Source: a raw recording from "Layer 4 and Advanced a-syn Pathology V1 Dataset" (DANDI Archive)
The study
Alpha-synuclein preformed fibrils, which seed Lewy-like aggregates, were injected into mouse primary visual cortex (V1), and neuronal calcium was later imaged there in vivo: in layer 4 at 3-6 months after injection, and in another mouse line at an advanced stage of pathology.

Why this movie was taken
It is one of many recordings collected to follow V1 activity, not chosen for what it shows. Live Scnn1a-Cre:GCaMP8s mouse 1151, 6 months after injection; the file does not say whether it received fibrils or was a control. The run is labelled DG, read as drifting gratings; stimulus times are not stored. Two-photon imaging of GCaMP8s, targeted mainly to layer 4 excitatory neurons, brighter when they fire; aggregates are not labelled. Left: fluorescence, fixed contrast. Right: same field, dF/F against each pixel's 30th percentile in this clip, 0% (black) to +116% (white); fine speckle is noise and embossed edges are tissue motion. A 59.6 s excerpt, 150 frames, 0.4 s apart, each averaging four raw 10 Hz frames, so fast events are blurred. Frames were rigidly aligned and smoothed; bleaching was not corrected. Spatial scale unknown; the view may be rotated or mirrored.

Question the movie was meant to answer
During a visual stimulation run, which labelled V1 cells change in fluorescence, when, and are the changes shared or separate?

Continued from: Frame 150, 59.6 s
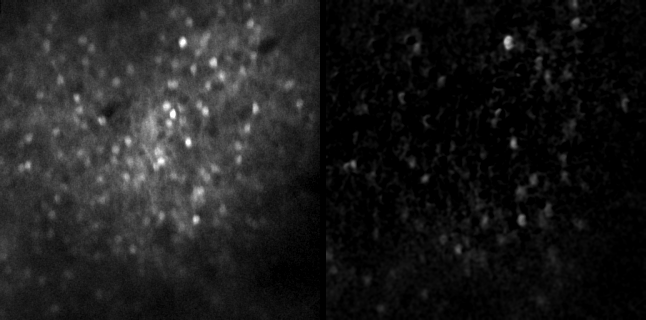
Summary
Layer 4 excitatory neurons receive thalamic input amplified by intracortical excitation (PMC5199194), and spiking admits calcium that brightens GCaMP8s. Here, activity passed continually among small sets of cells. Staggered neurons (1.2-4.0 s) gave way to a local group (7.6 s) and a marginal group (10-12 s). One marginal neuron, already active at 3-5 s, stayed bright from about 10 to 25 s, while central and vessel-side cells came and went. A broader set joined at 23.2-23.6 s. A touching central pair then switched on (24.0-25.2 s), in the reverse of its order near 13 s, and separated, one member remaining bright to about 32 s. Strong single-cell flares followed at 36.0 and 41.6 s, and a second marginal neuron was active for most of 40-58 s. Many separated cells rose together at 50.8-51.6 s, and turnover continued to 59.6 s. Many cells rose within a frame or two and fell to half in about 1-3 s, longer than the sub-second decay of jGCaMP8 sensors in other work (PMC10060165), so firing probably tapered rather than stopped.

The field-wide diffuse signal rose and fell in steps of up to 10-14%. Quiet somata and dark gaps, including vessels, usually changed about as much as neuropil, so these steps are probably mainly image brightness, not drive. Overall brightness was also lower in the last third, which makes the early neuropil look more active. Patches on one side, as at 10.0 s, may be local neuropil activity.

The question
Partly answered. The movie shows which cells change and when, to about 0.4 s. Separate timing is the clearer result: marginal cells dominate at 12.0 s, only one of these remains very bright at 20.8 s, a central neuron is strong at 30.8 s, and touching cells start and stop apart. The best evidence for shared change is in somata: about ten separated cells begin rising within 0.8 s by 50.8 s, unlikely if their timings were independent (about 3% of shuffles). Joint recruitment at 23.2-23.6 s is suggestive but could be chance. The field-wide diffuse steps do not show shared input, because quiet cells follow them and similar steps occur in other recordings, including a spontaneous run of this mouse. Without stimulus times, tuning, spontaneous firing and arousal cannot be distinguished, and nothing can be attributed to alpha-synuclein.

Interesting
1. One marginal neuron stayed strongly elevated for about 15 s (10-25 s), another for most of 40-58 s, and one touching-pair member for about 8 s. This could mean sustained drive, repeated responses or abnormal excitability. I am confident of the persistence, not the cause. Spike inference from 10 Hz data, stimulus logs and treated-versus-control comparisons would test it.

2. The touching pair came on sequentially near 13 s and again at 24 s, in opposite order, and then diverged. Neither cell therefore reliably leads; partly different inputs or tuning are possible. I am confident of the order, not of the cause, with two episodes. Measure lag and tuning across many trials with signal unmixing, then test shared input with paired recordings.

3. A sparse stretch at 48.8-50.4 s, deepened by dimming of the whole image, ended as separated neurons rose together at 50.8-51.6 s, the top soma about half a second ahead. This could reflect a change of cortical state or stimulus onset. I am fairly sure of the joint rise, which is far larger than the brightness changes. Locomotion, pupil and stimulus records would separate these, and a calcium-independent fluorophore would track brightness and motion.

